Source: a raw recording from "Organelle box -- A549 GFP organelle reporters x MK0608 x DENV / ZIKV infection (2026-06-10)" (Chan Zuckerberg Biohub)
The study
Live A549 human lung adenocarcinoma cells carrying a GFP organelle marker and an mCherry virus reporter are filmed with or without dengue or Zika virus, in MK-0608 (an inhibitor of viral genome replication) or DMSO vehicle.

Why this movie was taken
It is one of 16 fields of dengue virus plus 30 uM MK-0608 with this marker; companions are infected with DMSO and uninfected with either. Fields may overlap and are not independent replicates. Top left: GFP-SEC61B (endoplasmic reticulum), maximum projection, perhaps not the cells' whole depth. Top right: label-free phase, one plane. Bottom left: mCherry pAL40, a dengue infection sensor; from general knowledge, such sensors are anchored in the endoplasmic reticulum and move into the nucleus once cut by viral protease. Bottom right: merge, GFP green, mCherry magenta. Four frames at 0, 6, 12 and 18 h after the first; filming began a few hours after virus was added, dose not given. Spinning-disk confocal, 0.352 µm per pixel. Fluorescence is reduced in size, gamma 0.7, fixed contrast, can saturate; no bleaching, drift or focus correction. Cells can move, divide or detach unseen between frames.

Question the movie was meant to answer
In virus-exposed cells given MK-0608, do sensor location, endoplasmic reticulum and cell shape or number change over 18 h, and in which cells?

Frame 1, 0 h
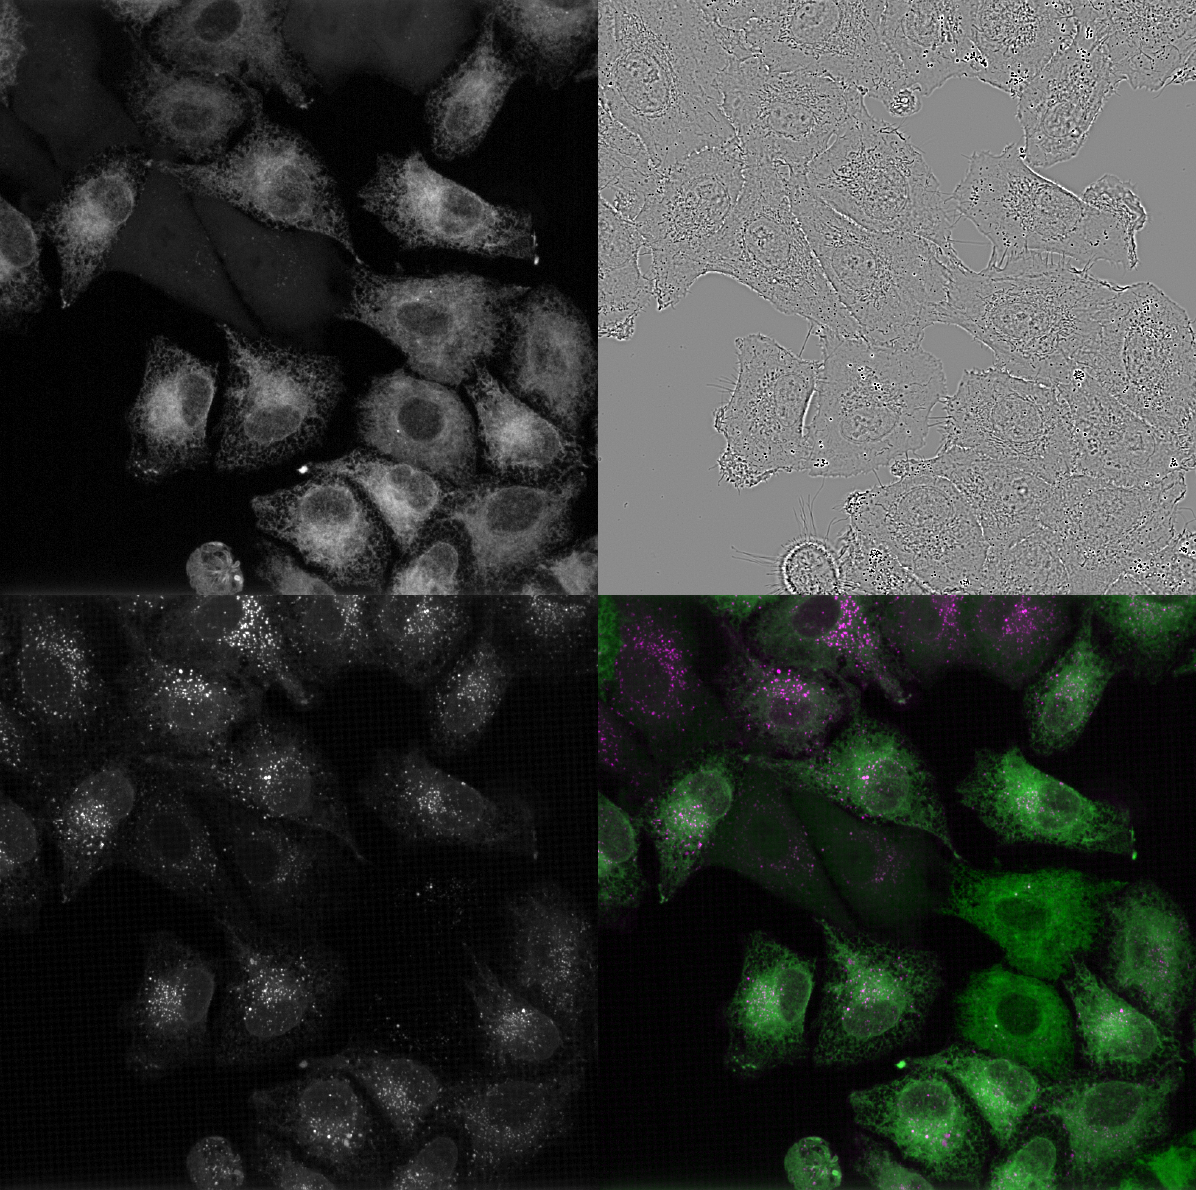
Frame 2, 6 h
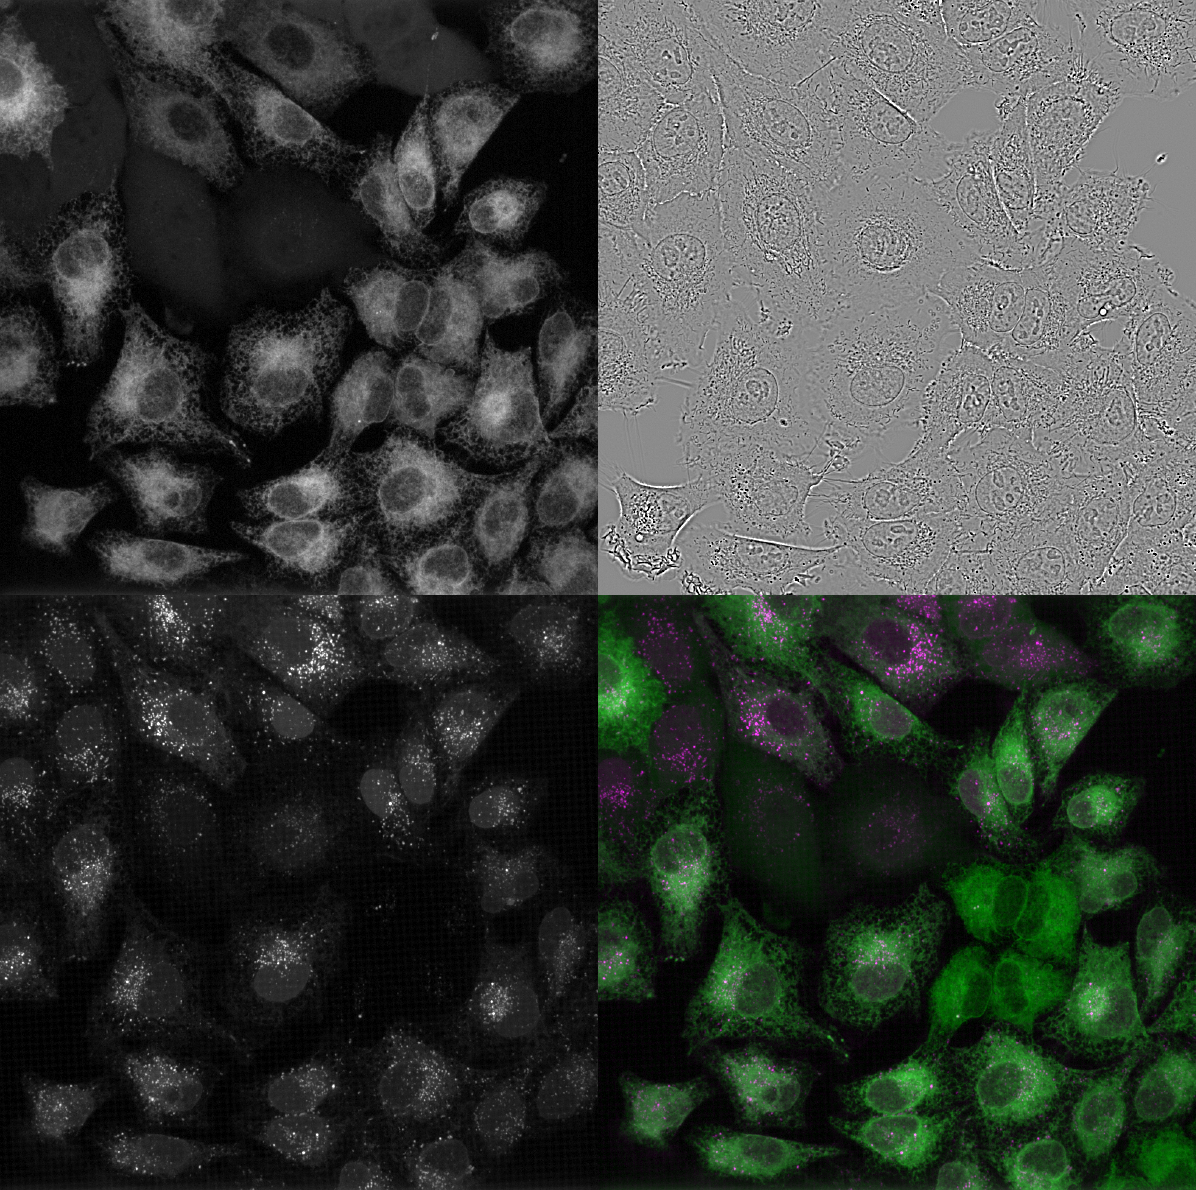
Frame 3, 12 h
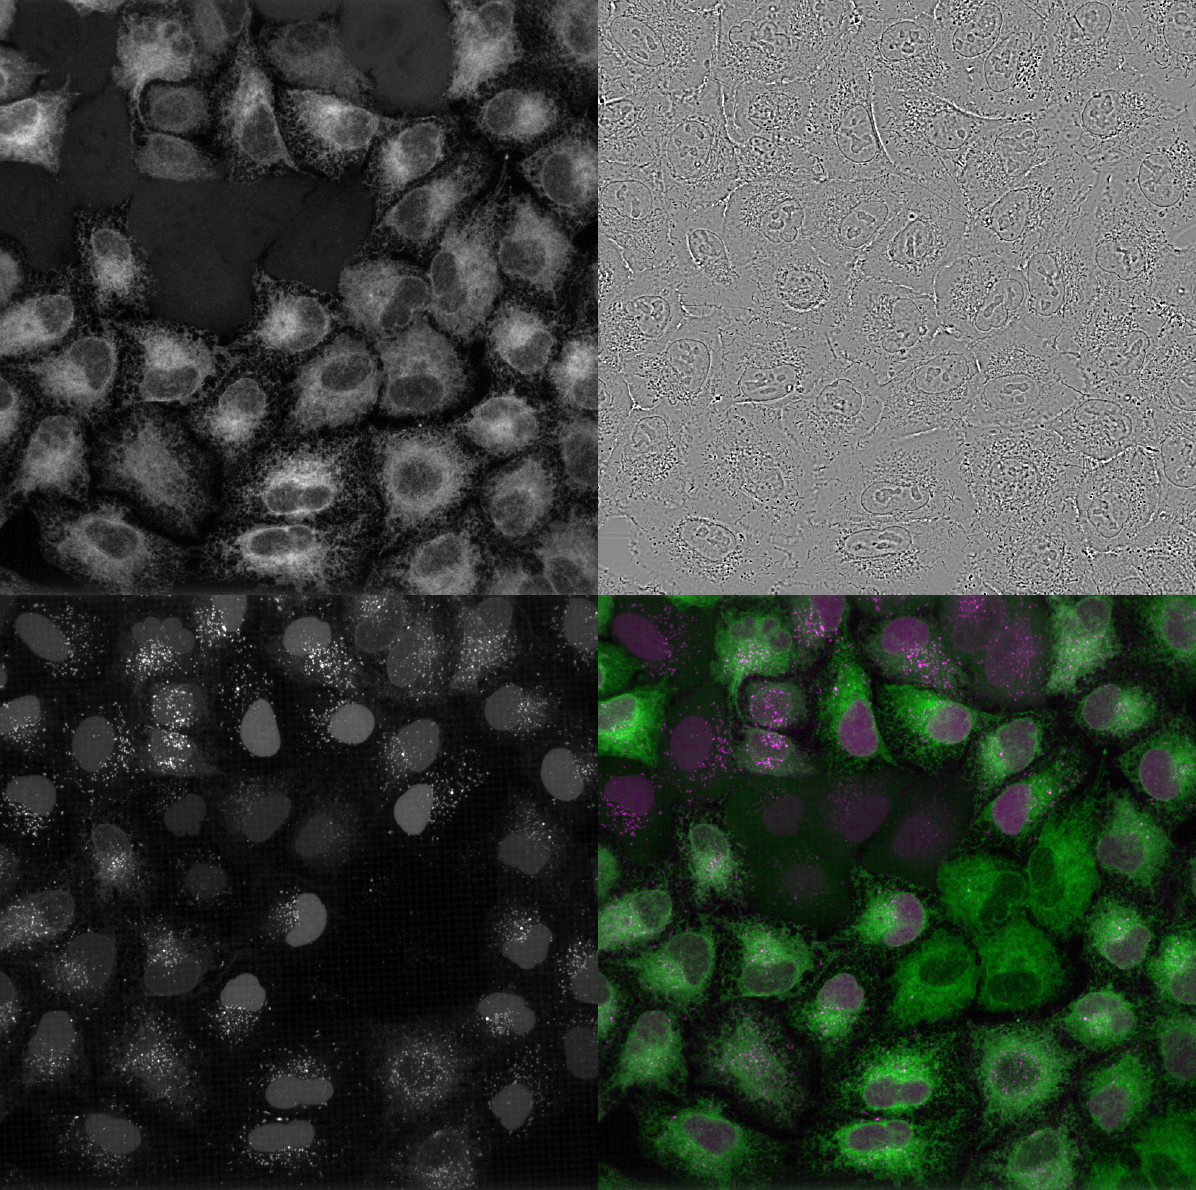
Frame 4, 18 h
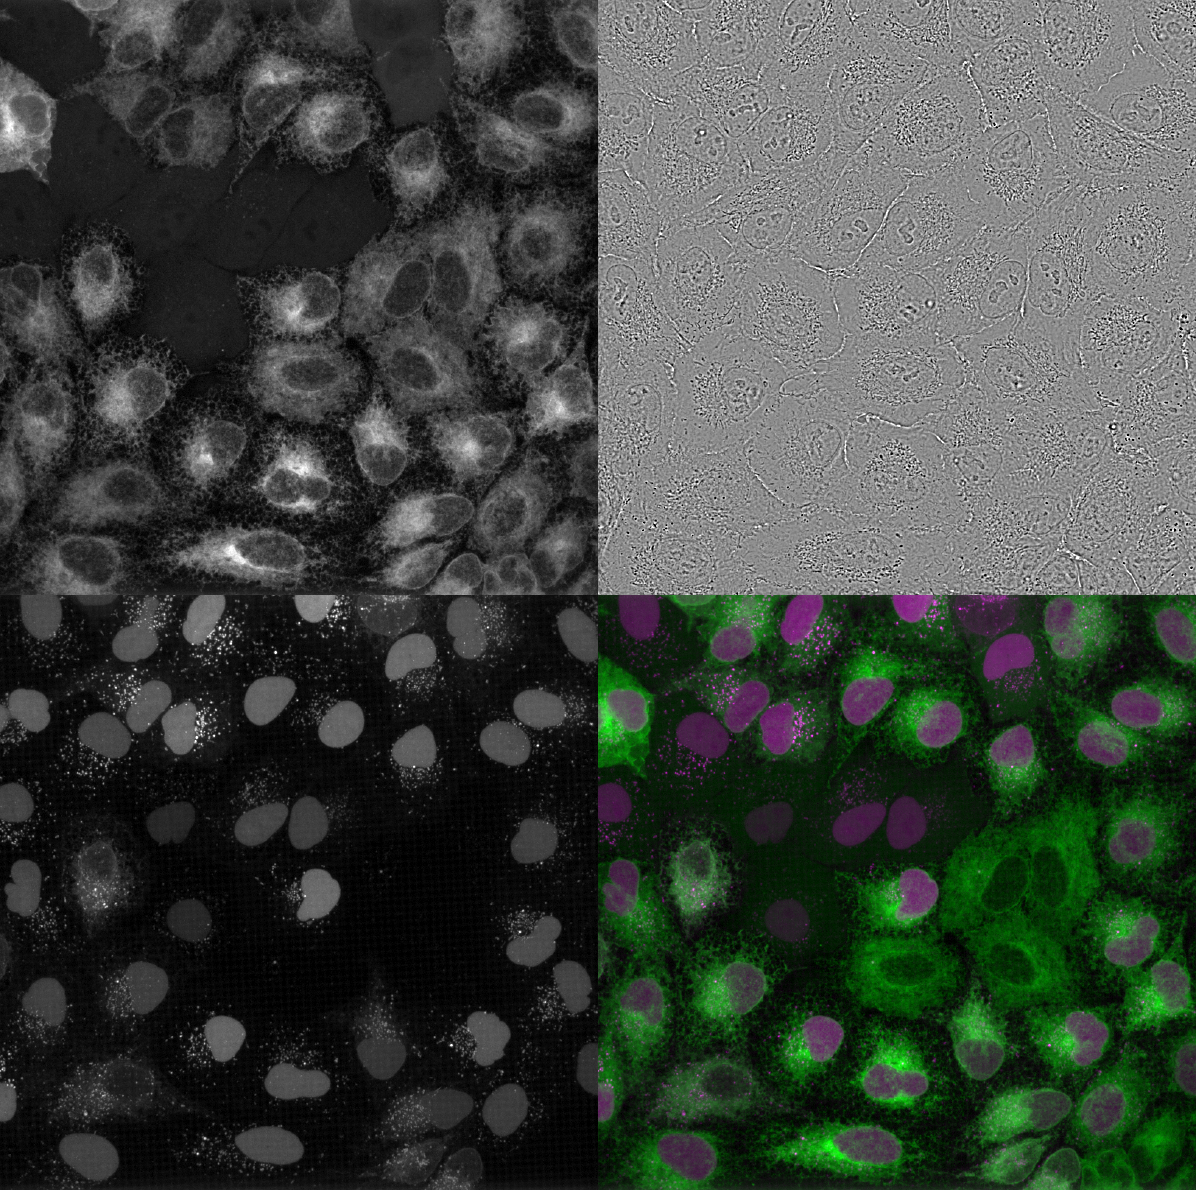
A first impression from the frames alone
Dengue sensor release is delayed by MK-0608 but then reaches nearly every reporting cell. Nuclei exceeding their surroundings more than threefold rise from none at 0 h to about 3 at 6 h, 28 at 12 h and 36 at 18 h (counts from the notes). Uninfected fields stay at two or fewer, and a drug-free infected field has about 22 at 6 h and 43 at 12 h. A polymerase inhibitor that worked fully should leave only protease translated from incoming genomes, so near-complete late release is unexpected. It could reflect slow accumulation of that protease against a very sensitive sensor, residual replication, or late loss of active drug. Replication escape is an inference because no viral RNA is marked.

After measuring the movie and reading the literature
Antiviral delays dengue sensor release, doesn't prevent it
In two fields of one dengue-exposed, drug-treated well, a sensor of viral protease entered the nucleus about four to six hours later than in two fields of an infected well without drug, but had still done so in roughly nine of ten sensor-bearing cells by 18 hours.

Dengue makes a protease that is thought to cut an ER-anchored red sensor so that it enters the nucleus (general knowledge; published sensors of this design). MK-0608 is meant to stop copying of the viral genome. The first reader saw the sensor enter nuclei late but almost everywhere despite drug.

What cannot be tested comes first. There is one well per condition, dose and drug timing are not given, and no viral RNA or protein is marked. Why release is late, and why it still happens, is therefore inference.

The observation itself holds. Flat nuclei over three times brighter than their rim number 0, 0, 22 and 39 at 0, 6, 12 and 18 h in this field, and 1, 2, 22 and 52 in a second field of the well. Two drug-free infected fields already have 47 and 37 at 12 h. One uninfected field with drug has none; one without drug has a single false count. By eye about 5 of 44 and 7 of 59 sensor-bearing cells remain unfilled at 18 h, so "nearly every" means roughly nine in ten. Half-filling is typically 4-6 h later in the drug well, a coarse figure from 6 h sampling.

"Unexpected" is weaker. A cut sensor stays cut, so slow protease production ends in the same place. In the drug fields, matched filled nuclei brightened 1.4 times between 12 and 18 h; drug-free ones rose 1.1-1.2 times. Less and later protease is the simplest account. Residual copying is plausible, as the same compound cut Zika only 1.7 log10 at 22 uM in Vero cells. Protease from incoming genomes alone is not excluded.

The ER adds a limited clue. Very bright compact ER masses number 18 and 18 at 18 h in drug-free infected fields, 1 and 0 with drug, 0 and 0 uninfected, and the contrast holds over four cut-offs. But at the laxest, this drug field has 20, more than the 2 and 7 uninfected though fewer than 68 and 56 drug-free. So ER concentration is reduced, not absent. One of four matched field comparisons is not significant (p 0.09), and the counter fires on a few cells at 0 h. Maximum projection could exaggerate ER piled beside rounded cells; it could not create filled nuclei seen in infected fields only. Less virus in the drug well would explain the delay and the ER alike.

No paper accompanies the record. The nearest opened, PMC9640912, films a similar sensor without drug in the passages read, with half-maximum near 14 h after infection. What is new is the drug time course in one well. Practically, an 18 h sensor count alone would understate the difference between these wells. Useful, but largely expected of a one-way sensor.

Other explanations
1. Drug toxicity or leak puts sensor in nuclei. Against: 0 filled nuclei in the one uninfected+MK field at all four times. About 1-2%.
2. Less virus or earlier filming in well D1, delay not due to drug. For: one well per arm; dose and exact timing not given; it would also explain fewer ER masses. Against: two fields per arm agree, and 0 h frames look alike, but that cannot show equal virus. About 12%; it affects the delay, not the late filling.
3. Drug loss or breakdown late in filming. Against, weakly: some filled nuclei already at 12 h (22 in each field). Not testable. About 5-8%; re-dosing would test it.
4. Drug added after replication began. Time of addition is not given. Possible route to an incomplete block.
5. Artefact of segmentation, focus, bleaching, projection or display. Filled nuclei are plain by eye, contrast is fixed and the same code gives 0-1 in uninfected fields. About 1% for the sensor result. The ER measure is more exposed: GFP is a maximum projection, so ER piled above or beside rounded cells can look concentrated.

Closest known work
Nearest, PMC9640912 (opened in passages): ER-anchored NLS reporter in U2OS; dengue at MOI 10; translocation starts about 8 h after infection, half-maximum about 14 h; none in mock. Same readout and drug-free time scale; no polymerase inhibitor in the passages read. It reports that release rises with ER expansion. What is left as new: the time course under MK-0608 in A549, and release with few compact ER masses.
PMC12336820 (opened in passages): same reporter family; half-times about 13 and 17 h by cleavage sequence, so timing depends on sensor sensitivity.
PMC4862633 (opened in passages): same compound against Zika in Vero; incomplete reduction at 22 uM; activity largely kept if added up to about 10 h. No live sensor.
PMC12928577 (opened in passages): MK-0608 active against DENV2 in A549, antigen at 24 h; a polymerase-dead West Nile replicon gave over 90% fewer GFP-positive cells than wild type, which speaks against strong expression from input RNA in that different assay.
PMC11271582 (keyword passages only; abstract): another dengue inhibitor blocking replication organelle formation.
PMC5697845 (abstract only): dengue-protease-released nuclear Cre.

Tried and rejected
First segmentation outlined whole cells and called uninfected cells positive; replaced by an edge-based nuclear measure.
Nuclear shape did not separate the arms.
ER concentration by nucleus went partly against the ER claim: main drug field at 18 h (2.70) against C1_1 at 12 h (3.00) gives p 0.09; the other three 18 h drug v 12 h DMSO pairs give p of 0.0015 or less. Pooled p values at matched sensor brightness (0.04, 0.014, 0.017 v 12 h) lean on C1_6 and treat cells as independent.
The bright-mass counter also fires at 0 h, when little virus effect is expected: 3 and 6 in drug fields, 3 and 3 in drug-free, 1 and 2 uninfected; rounded cells are a likely cause.
Folder other9 was present unrequested and of unknown identity; 0 filled nuclei, not counted.

